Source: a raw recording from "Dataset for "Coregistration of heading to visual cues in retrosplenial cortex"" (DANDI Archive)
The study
The authors image calcium activity in posterior dysgranular retrosplenial cortex of awake, head-fixed mice inside a round, air-floated chamber with visual cues on its wall, and ask how this cortex aligns the sense of heading with visual landmarks.

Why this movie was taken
It is one of many recordings in the collection, not chosen for what it shows. A motor turns the chamber (wall and floor) around female mouse SKKS090. The wall carries the second of two cue sets, swapped between recordings; this is the first rotation block, lit according to the protocol. Excitatory neurons express GCaMP6s (Slc17a7-Cre transgenic; brighter when calcium rises from firing), imaged by two-photon at cell-body level. One fluorescence panel, 1.63 µm per pixel (about 780 µm across). 150 frames, 0.4 s apart, 0 to 59.6 s, each averaging 4 raw frames; timing assumes the paper's 10 frames/s (the file states about 20). Heading relative to the chamber starts at 153° and increases by about 21° per second; full turns end at 17.5, 35.0 and 52.4 s. Cue positions were not recorded. Sideways motion was corrected; focus shifts and bleaching were not. Contrast is fixed; the picture may be rotated or mirrored.

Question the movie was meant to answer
Which neurons change fluorescence as the chamber turns, when, and does their activity bear any consistent relation to heading across turns?

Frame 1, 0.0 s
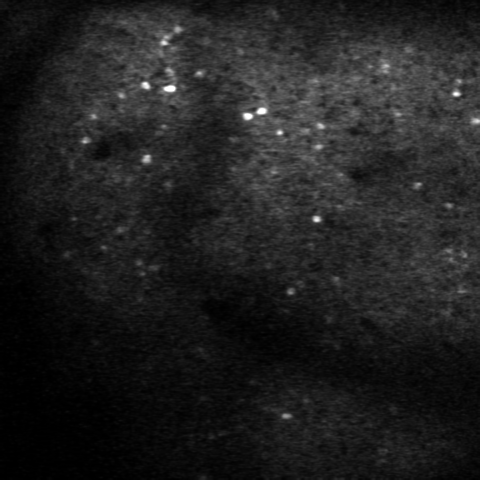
Excitatory neurons of dysgranular retrosplenial cortex sit here in a felt of their own dendrites and axons. This area receives visual input and head-direction signals relayed largely through the anterior thalamus, so it is well placed to tie the sense of heading to landmarks. When a neuron fires, calcium enters through voltage-gated channels and GCaMP6s brightens. The indicator rises over a few hundred milliseconds and decays over a second or more, so at 21° per second a brief burst would smear across tens of degrees after the preferred heading. Because the head is fixed and the chamber turns, the vestibular organs report no rotation, and wall cues and floor motion must carry the heading signal. A heading-tuned cell should brighten at the same angle on each turn.

At 153°, a few dozen compact, soma-sized cells stand out, including a closely spaced pair and several clustered neurons on the other side of a dark band. Most of the population merges into dim neuropil, as expected if firing is sparse. Broad dark bands are probably shadows of overlying vessels, so silence there is hard to judge. One frame cannot separate firing cells from those with constantly high indicator or resting calcium; only changes over time can.

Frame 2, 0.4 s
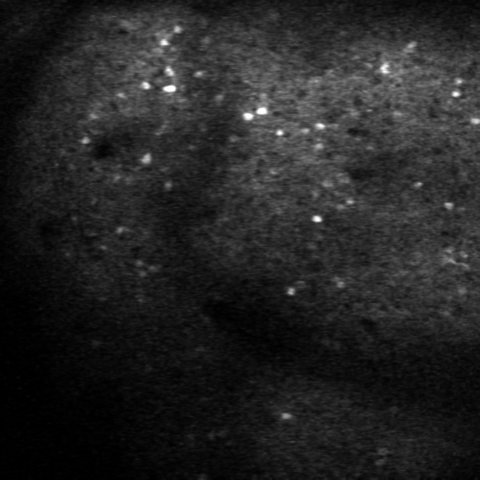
A scattered subset of excitatory neurons brightens as heading passes from 153° to about 161°, but part of this is probably a slight change in focal depth rather than firing. A neuron in the bright neuropil far across from the close pair gains signal, as does one in the cluster beyond the dark band. A small soma emerges from the neuropil near the lone bright cell, and a thin neurite becomes visible elsewhere. GCaMP6s can rise this much in 0.4 s after a burst, so calcium entry is plausible for the strongest of these.

However, dark soma-sized gaps in the neuropil also become clearer, and at least one cell changes outline, which fits tissue moving axially, perhaps as the animal adjusts its posture. The close pair stays about equally bright. Neurons that really fired should decay over the next second or two; those brought into focus need not.

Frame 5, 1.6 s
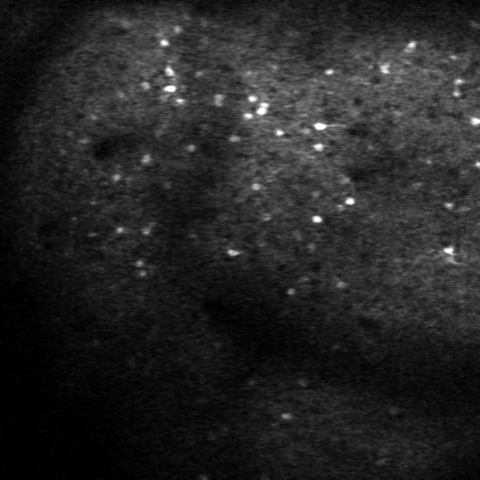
More excitatory neurons are becoming active as heading moves from about 161° to 186°, and their staggered onsets fit separate bursts of firing better than one step in focus. The small soma near the lone bright cell rises sharply by 0.8 s and stays bright, which favours calcium entry over the earlier focus explanation for that cell. Two neurons then appear against the close pair by 1.2 s while one member of the pair dims. Another soma nearby climbs through the interval until a thin process stands out beside it, probably a dendrite filling with calcium. Farther away, the neuron with the visible neurite also brightens strongly.

Several cells fade, including one in the cluster beyond the dark band, while the lone bright cell holds steady. Opposite changes in neighbours argue against a uniform gain change. However, a dark gap changes shape, so axial drift may still expose or hide some cells. Heading tuning cannot be judged until these angles recur.

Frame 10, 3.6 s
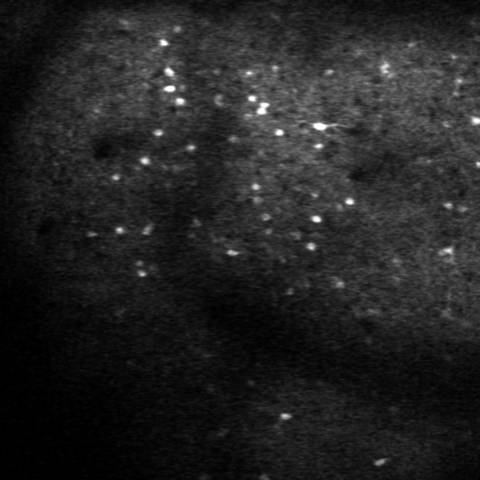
The active set of excitatory neurons is turning over as heading moves from about 186° to 227°, with new cells recruited while others decay. In the group beyond the dark band, a soma absent at first appears by 2.0 s and is bright by 2.8 s, and a neighbour in that group strengthens too. Another soma, between the brighter cells in the middle of the field, climbs more gradually to 3.6 s, which probably reflects repeated firing adding calcium faster than GCaMP6s decays.

The strongly active neuron with one process now shows a second on its opposite side from about 2.8 s. Calcium spreading into two dendrites would explain this, though a small focus change could also expose one. Meanwhile the member of the close pair that had begun to dim loses more than half its remaining signal over about 2 s while its partner stays bright, and a neuron at the far edge of the bright neuropil also fades, consistent with indicator decay after firing stops. The distant neuron with a neurite also weakens and loses sight of it. Many bright cells persist across these 40°, so they show no sharp tuning so far.

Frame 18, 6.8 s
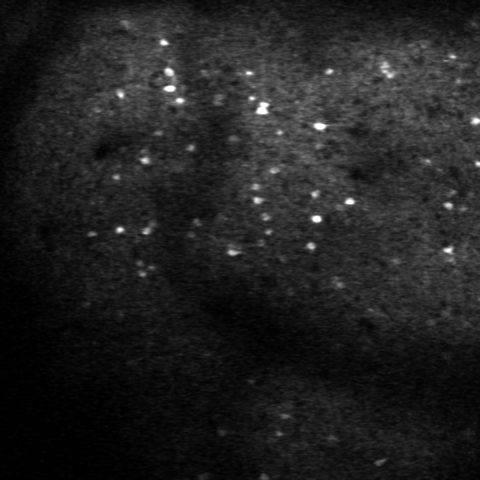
Activity keeps passing between excitatory neurons as heading moves from about 227° to 293°, with staggered onsets and decays that favour separate bursts of firing. Below the neuron with two processes, a soma falls to about half by 4.8 s and keeps fading, while another between it and the close pair's site dims more slowly. The isolated neuron across the broad dark shadow also falls between 4.0 and 5.2 s. Meanwhile a soma in the middle of the field strengthens from about 4.8 s (253°) and peaks near 6 s, a neighbour emerges by about 5.2 s, and a cell nearer the cortex's bright edge rises at about the same time. Beyond the dark band, another neuron appears only by 6.4 s.

The two-process neuron loses sight of one process between about 4.8 and 6.0 s and most of the other by 6.0 to 6.8 s, though its soma stays bright. Thin dendrites probably clear calcium faster, but slight defocus or a saturated soma could look similar.

The dimming member of the close pair is lost by about 5.6 s, so it fired only early in this turn, while its partner and several other cells have stayed bright through about 140°. High resting fluorescence or sustained firing fits those better than narrow heading tuning.

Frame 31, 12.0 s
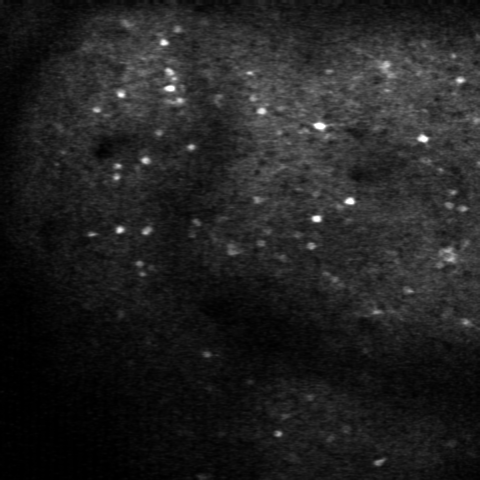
Activity moves to new excitatory neurons as heading passes through 0° to about 40°. A soma only faint earlier brightens at about 11.2 s and is strong by 12.0 s (about 23° to 40°), a clear candidate to check when these angles recur. A neuron inside the dark band, already visible, strengthens at about 10.0 s, so that shadow dims activity without hiding it completely. In the bright neuropil's far group, a cell flares at 7.6 s and fades by 8.4 s, as a brief burst would. Two touching cells near the two-process neuron, the larger being what remains of the close pair, fade at different times, the smaller first, and several central somata also decay.

The two-process neuron shows its thin process again, clearest at 11.2 s, while a curved process appears beside another persistently bright soma from about 9.6 to 11.2 s. Calcium entering dendrites could explain both, and saturated somata may conceal such changes. A small focus shift probably also contributes: at 7.6 s and again at 12.0 s the fine texture of the neuropil between cells briefly departs from that of the frames around it. Several somata have now stayed bright through nearly 250°, further evidence against narrow tuning in those cells.

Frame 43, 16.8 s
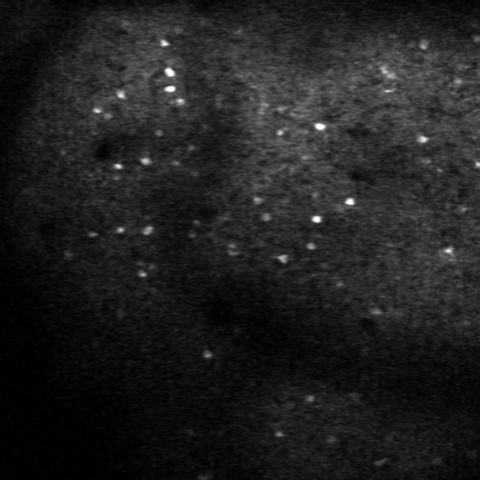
The excitatory population keeps handing activity from cell to cell as heading moves from about 40° to 139°, almost completing the first turn. A soma in the bright neuropil fades by about 13.6 s while one almost touching it flares and decays over the next 2 s. Nearer the middle of the field, two neurons emerge together at about 13.6 s (73°). One weakens by 16.0 s, while the other stays bright with a short process, suggesting continued firing. A neuron near the cortex's bright edge peaks at 14.4 to 15.2 s (89° to 106°), and another appears only at 16.0 s (122°).

These staggered, cell-specific transients favour firing over a shared focus shift, although a diffuse patch that becomes one compact soma may partly reflect axial drift. Several bright somata have persisted through almost a full turn. The transient cells could be heading-tuned, but equally could reflect movement, arousal or chance bursts, since no angle has yet recurred.

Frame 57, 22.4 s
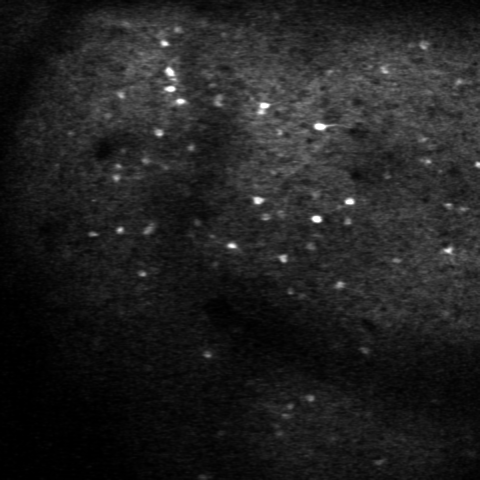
Excitatory neurons begin a second turn, with activity passing from cell to cell through about 139° to 254°. By 17.6 s (about 158°) two central somata flare together. One is the surviving member of the original close pair, which was bright at 153° when the recording began and had gone dark by about 15 s. Both then decline over several seconds, but beside that one a touching neuron rises from 21.6 s and becomes the brighter of the two by 22.4 s. This opposite timing favours separate firing over a shared focus change.

Another central soma climbs from about 20.8 s and most steeply at 22.0 to 22.4 s (about 245° to 254°), close to where it began strengthening on the first turn (about 253°). One at the edge of the dark strip turns on by 21.6 s (237°), and a soma past the end of the row beyond the dark band brightens only at 22.4 s. These recurrences are suggestive, but two passes are thin evidence of tuning.

A persistently bright neuron displays a long thin process, probably a dendrite with raised calcium, although sharper neuropil gaps leave axial drift possible. Two bright neighbours in the row beyond the dark band and several other somata remain bright past a full turn, so they show no visible heading preference.

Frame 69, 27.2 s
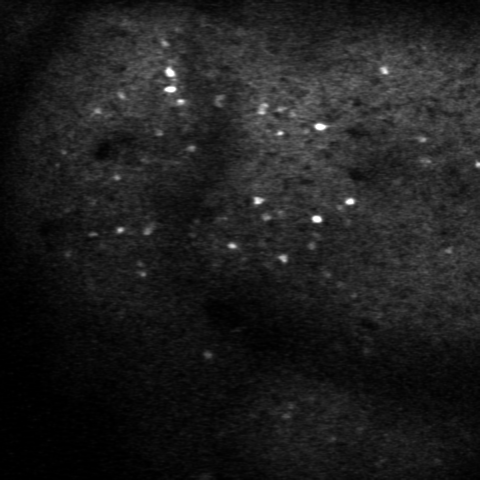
Activity keeps moving between excitatory neurons as heading goes from about 254° to 352°. The neuron that had outshone its touching partner decays from about 24.0 s and is dim by 25.6 s, while the partner changes little, consistent with calcium clearing after one cell stops firing. Nearby, two small somata flare by 24.8 s (303°). The one beside the long-process neuron is nearly gone by 26.4 s, while the other fades more slowly. A soma near the dark patch on the far side of the dark strip peaks around 25.6 s (320°); it also flared near 320° to 340° on the first turn, so it is worth following. Another along the strip sharpens abruptly then.

The soma past the end of the row beyond the dark band fades steadily. Several cells in that region sink together by about 25.6 s, so a shared focus change could contribute there.

The long process vanishes by 24.0 s, returns at 26.4 s and is lost again 0.8 s later. Such a quick loss favours axial movement, weakening the earlier dendritic-calcium reading. The two bright neighbours in the row have stayed bright at all headings so far, and the new flares still need matching angles on later turns to count as tuning.

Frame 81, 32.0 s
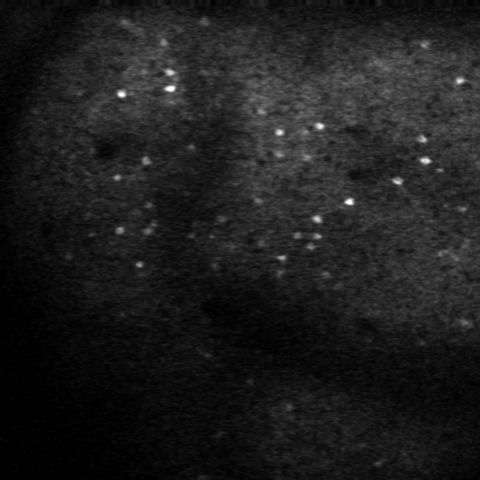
Until about 31.2 s, excitatory neurons keep trading activity as heading passes from about 352° through 0° to 75°. One soma in the middle bright neuropil flares at 28.0 s (9°) and loses more than half its rise in 0.8 s, as expected for transgenic GCaMP6s, whose signal halves in roughly 0.4 to 0.65 s in other mouse lines [PMC4177405]. A cell near the dark patch beyond the dark band strengthens by 28.8 s (25°) and persists. A central soma dims steadily over about 4 s, consistent with calcium clearing as firing wanes.

The change from 31.2 to 32.0 s is different: many neurons appear together across the field, while several established somata and a ring-shaped cell fade or vanish. The long-process neuron, the lone bright cell and one of the two bright neighbours beyond the dark band dim too, after staying bright at nearly every heading. The fine texture of the neuropil between cells also changes more sharply than at any time so far. So broad a swap fits the brain moving axially, perhaps as the mouse shifts posture, better than simultaneous firing, though some new cells may truly be active. Cells newly bright near 91° therefore cannot yet count as heading-tuned.

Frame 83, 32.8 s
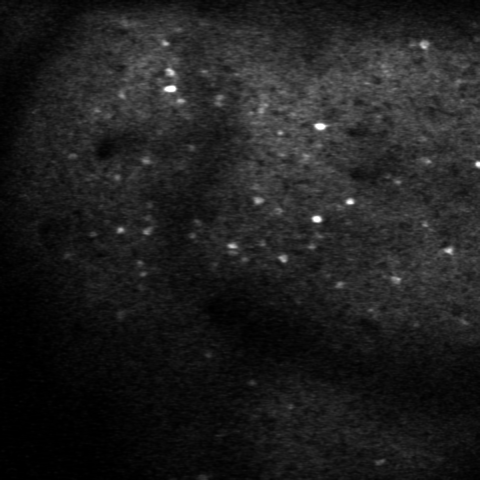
The cortex is probably settling back toward its earlier depth after the brief axial shift at 32.0 s, so most changes from about 91° to 108° are better read as neurons re-entering or leaving focus than as firing. Several somata prominent at 32.0 s, including three in the far bright neuropil, dim together by 32.4 s and are faint or lost by 32.8 s. Indicator decay alone could be nearly this fast, but unrelated bursts would not end in step, and the fine neuropil texture between cells returns to its earlier form within the same 0.4 s.

Over the same two steps, the long-process neuron and one of the two bright neighbours beyond the dark band brighten again, another central soma strengthens, and cells emerge near the far edge and in the neuropil below it. A process reappears briefly at 32.4 s and fades, again favouring axial movement over dendritic calcium. One central soma stays bright throughout, perhaps because its body spans both depths.

This reversal strengthens the focus explanation: neither the 91° appearances nor these returns count as heading tuning, although real transients may be hidden among them.

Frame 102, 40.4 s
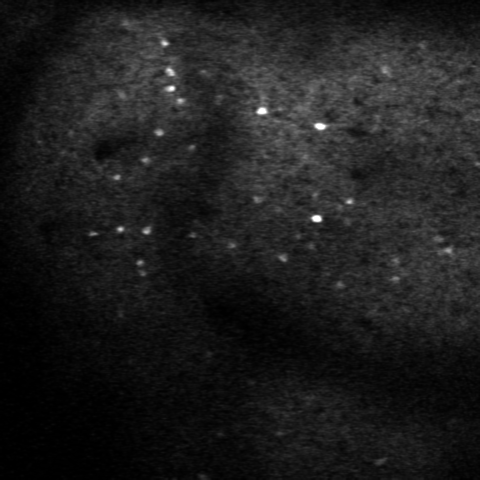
Excitatory neurons resume staggered activity as the third turn begins, between about 108° and 264°. A cell at the far edge of the bright neuropil decays between 34.0 and 36.8 s, while two small somata near the dark patch beyond the dark band brighten briefly at about 34.0 s. One of these flared near 320° on both earlier turns, so its response is not confined to one heading. At 36.0 s (about 178°) one soma in the bright neuropil turns on abruptly, weakens, then climbs higher by 40.4 s (264°). It is the surviving member of the original close pair, which also turned on near 158° a turn earlier, but two peaks within one turn fit repeated bursts better than one narrow heading field. A central soma also peaks around 36.8 s and then fades, as calcium clears.

The brighter of two neighbours in the row beyond the dark band dims by about half between 37 and 40 s. It stayed bright across these headings on earlier turns, so waning activity independent of heading is likelier than tuning. A cell beside it strengthens only near 264°. The central soma that climbed near 250° on the first two turns stays dim at that angle now, which weakens it as a tuned cell. Several cells beyond the dark band brighten together by 39.2 to 40.4 s, so focus may contribute there.

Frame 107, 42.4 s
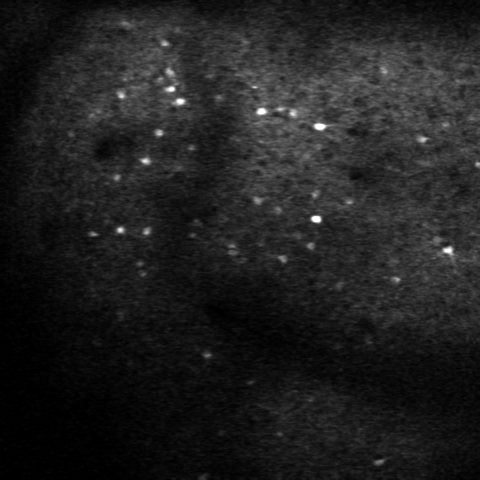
More excitatory neurons are recruited, one after another, as heading moves from about 264° to 305°. In the bright neuropil, a soma between two bright neurons, one of them only recently active again, emerges from about 41.2 to 41.6 s (281° to 289°) and climbs through 42.4 s. Another across that neuropil appears at 41.6 s and strengthens by 42.0 s. A third, already visible, brightens more steeply from 42.0 s and shows a short process, probably a dendrite. These staggered rises fit calcium entering during separate bursts.

In the row of four neurons beside the dark band, one soma jumps at 42.4 s while another dims, so their activity is not simply shared. Yet neuropil gaps sharpen and faint thin processes appear at about the same time, so slight axial movement may exaggerate the latest changes and the dendrite.

Other flares occurred near 285° to 303° on earlier turns, but they were not clearly in the same cells: the small somata that flared at 303° a turn ago stay dim or nearly so now. The brightest somata still persist, showing no sharp heading preference.

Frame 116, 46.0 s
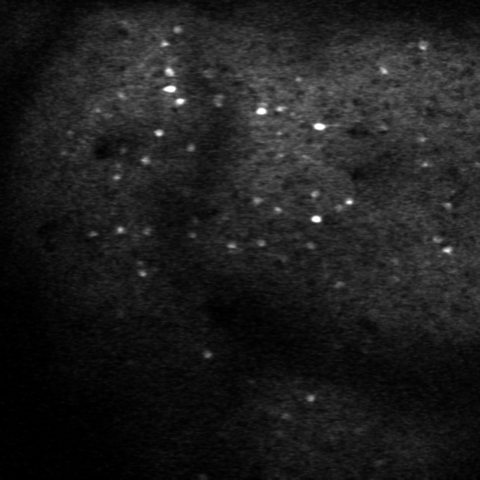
Activity passes to another set of excitatory neurons as heading moves from about 305° through 0° to 19°, with a brief axial shift probably mixed in near 44.0 s. In the bright neuropil, a soma emerges at 43.2 s, peaks near 44.0 s (338°) and weakens. The neuron beside it, already bright, loses about two thirds of its signal by 44.8 s, which fast calcium clearing or defocus could each give. At 44.0 s the long-process neuron also loses its usual process and shows one on its opposite side, then reverses by 44.8 s, which favours focus over dendritic calcium. The soma near the dark patch beyond the dark band brightens for a moment at 44.0 s, again near 340°, but the simultaneous shift makes this third recurrence uncertain.

Firing better explains the staggered changes afterwards: one soma rises at 44.8 s (355°) and decays, while another in the middle of the field strengthens from 45.6 s (11°). A soma beyond the broad dark shadow brightens by 44.0 to 44.8 s and persists.

Most of the brightest somata remain bright through 0°, still without a clear heading preference. These latest risers need matching responses on other turns before tuning is credible.

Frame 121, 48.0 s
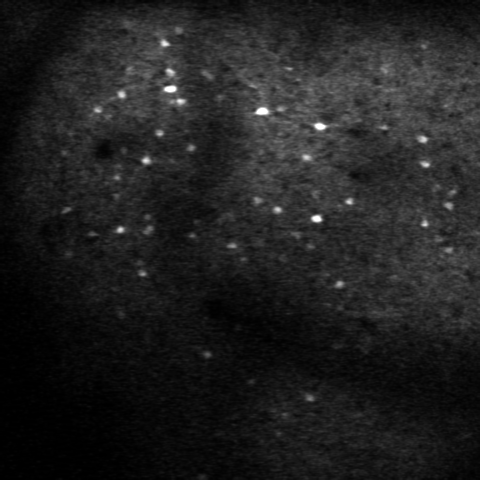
Activity is handed on to new excitatory neurons as heading moves from about 19° to 60°, although a small axial shift probably sharpens the later changes. A soma between the long-process neuron and the persistently bright cell below it is absent until 47.6 s (52°), then clear. The same soma flared near 9° on the previous turn, so its activity has not kept to one heading. Two somata across the neuropil also strengthen at 47.6 s, and another nearby emerges only at 48.0 s. One of these was strong from 40° to beyond 130° on the first turn but only faint on the second, so it has not recurred reliably. Two neurons in the group beyond the dark band start at different times, one from 46.8 s and its neighbour about 0.4 to 0.8 s later, which fits separate bursts.

Meanwhile a central soma fades by 47.2 s, and a cell at the far edge dims over about 1.5 s, at a pace consistent with calcium clearing. However, the long process is lost at 47.6 s, and thin processes appear elsewhere by 47.6 to 48.0 s, so some abrupt risers may have come into focus. The brightest somata still persist.

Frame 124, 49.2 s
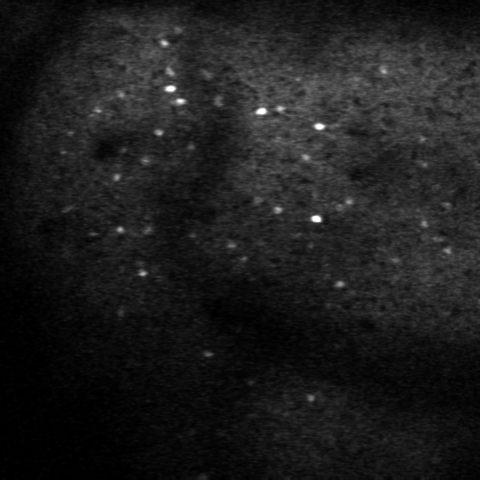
Excitatory neurons dim widely as heading moves from about 60° to 85°, and much of this is probably the cortex moving back out of the focal plane reached near 48.0 s. Two neighbours at the far edge of the bright neuropil drop sharply by 48.4 s and are faint by 49.2 s, while several cells nearby and across the dark band weaken over the same steps. A loss within about 1 s could be calcium clearing, but its timing is shared across distant cells. The rapid fading of recent risers also supports the earlier suspicion that some had merely come into focus.

Against this trend, a small soma beside a persistently bright neuron rises by 48.4 s (about 69°) and stays visible, another strengthens in the upper bright neuropil, and one brightens beyond the dark band. These may be firing, or cells at the newly focused depth. The brightest somata barely change, so they still show no sharp heading preference.

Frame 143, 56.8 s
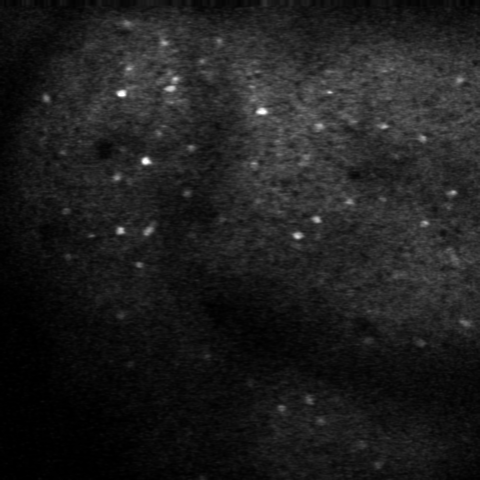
Excitatory neurons keep trading activity until about 55.6 s (218°), as heading passes from 85° through the end of the third turn; then the cortex probably shifts axially. By 50.4 s a soma beside a persistently bright neuron is lost, while a central one emerges and then weakens over about 2 s. Two cells in the row beyond the dark band fade by 52.8 s, brighten at 54.4 s (194°) and dim again about 1.2 s later. Near the dark band a soma enlarges from 54.4 s, and beyond the broad shadow a second soma joins its neighbour then. These staggered changes fit separate bursts.

By 56.8 s (243°), many somata appear across the field while those row cells, the long-process neuron and another persistently bright cell dim sharply. This resembles the swap at 32.0 s (91°), but at a different heading. The neuropil texture between cells now matches that earlier moment better than it matches the frames around it, as if the plane had reached a similar depth, so a focus change from the mouse moving explains both better than tuning. A newly exposed edge in the motion-corrected image supports movement. Some risers may still be firing, including one near the dark patch that was already brightening.

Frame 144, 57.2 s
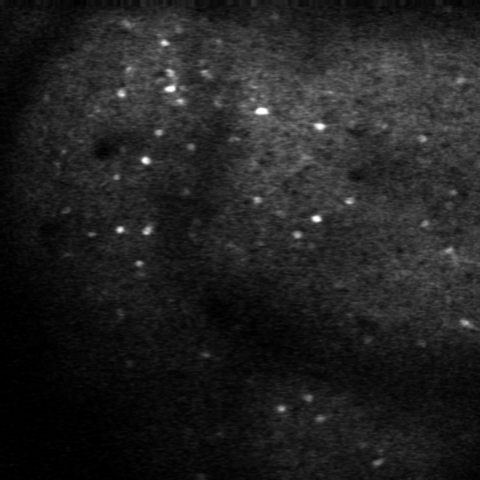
The cortex is probably still moving axially, perhaps back toward its earlier depth, so most changes as heading passes from about 243° to 252° are better read as neurons crossing the focal plane than as firing. Several somata prominent at 56.8 s, including one in the middle of the bright neuropil and one near the cortical edge, are almost lost within 0.4 s, faster than GCaMP6s normally clears. Over the same step, two neurons in the bright neuropil brighten strongly and another emerges below them. In the tight cluster across the dark strip, one soma brightens while a touching one gives way to a cell about a soma-width away. Thin processes, probably dendrites, also appear beside two far neurons.

This resembles the settling after 32.0 s. Two neighbours in the bright neuropil change in opposite directions, which firing could also produce, but one step cannot separate the two. None of these risers can count as heading-tuned.

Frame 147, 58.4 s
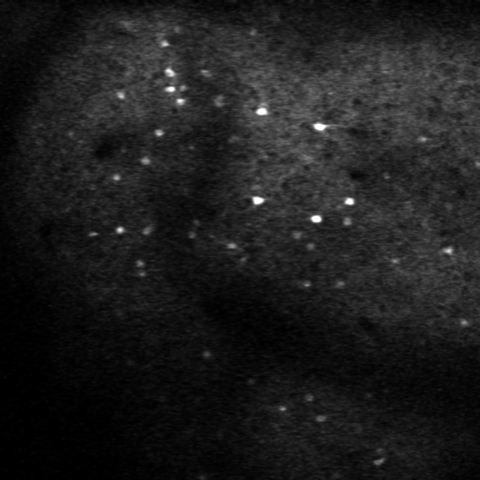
The cortex is probably still settling toward its earlier depth as heading passes from about 252° to 276°, with some firing likely mixed in. In the bright neuropil, one central soma jumps by 57.6 s (about 260°) with a short process and stays strong, and another brightens in the same step; a small soma below the latter emerges more gradually. That central soma also strengthened between about 240° and 280° on the first two turns, which hints at a heading preference, but it barely responded there on the third, and part of its jump now may be focus. A persistently bright neuron farther across regains its thin process by 58.4 s as dark neuropil gaps sharpen, again favouring focus over dendritic calcium.

Other cells follow their own timing. Across the dark strip, a soma holds until 57.6 s and then dims over two steps, while a small member of the tight cluster strengthens only at 58.4 s. Several faint somata near the broad shadow emerge from 58.0 s, as a central neighbour and a cell beyond that shadow fade. These paces fit calcium rising and clearing, but also slow axial drift.

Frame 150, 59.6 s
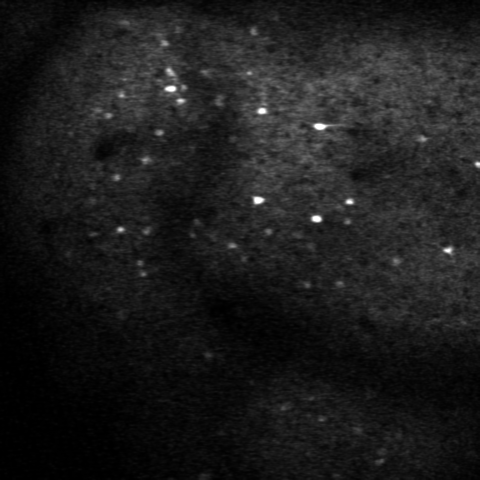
Excitatory neurons trade activity once more as heading moves from about 276° to 301°, with slight axial drift probably still contributing. In the row beside the dark band, one soma brightens by 59.2 to 59.6 s while its neighbours above and below dim, which separate firing explains better than focus. A neuron at the edge of the imaged cortex climbs from 58.8 s, and a faint central soma emerges by 59.2 s as two cells near it fade, consistent with calcium rising in one and clearing in others. Several cells beyond the broad shadow weaken together, however, so defocus may add to their decline.

That row also showed opposite changes near 305° one turn earlier, but a different member rose then, so this is not a repeat. The brightest neurons have persisted through nearly three and a half turns, apart from the suspected focus shifts. Most other cells fire transiently, and none shows an unambiguous heading preference by eye. The central soma that came on near 260° stays strong: it was active around this angle on the first two turns and weakly on the third. Whether the population as a whole repeats its pattern each turn needs traces from every cell.

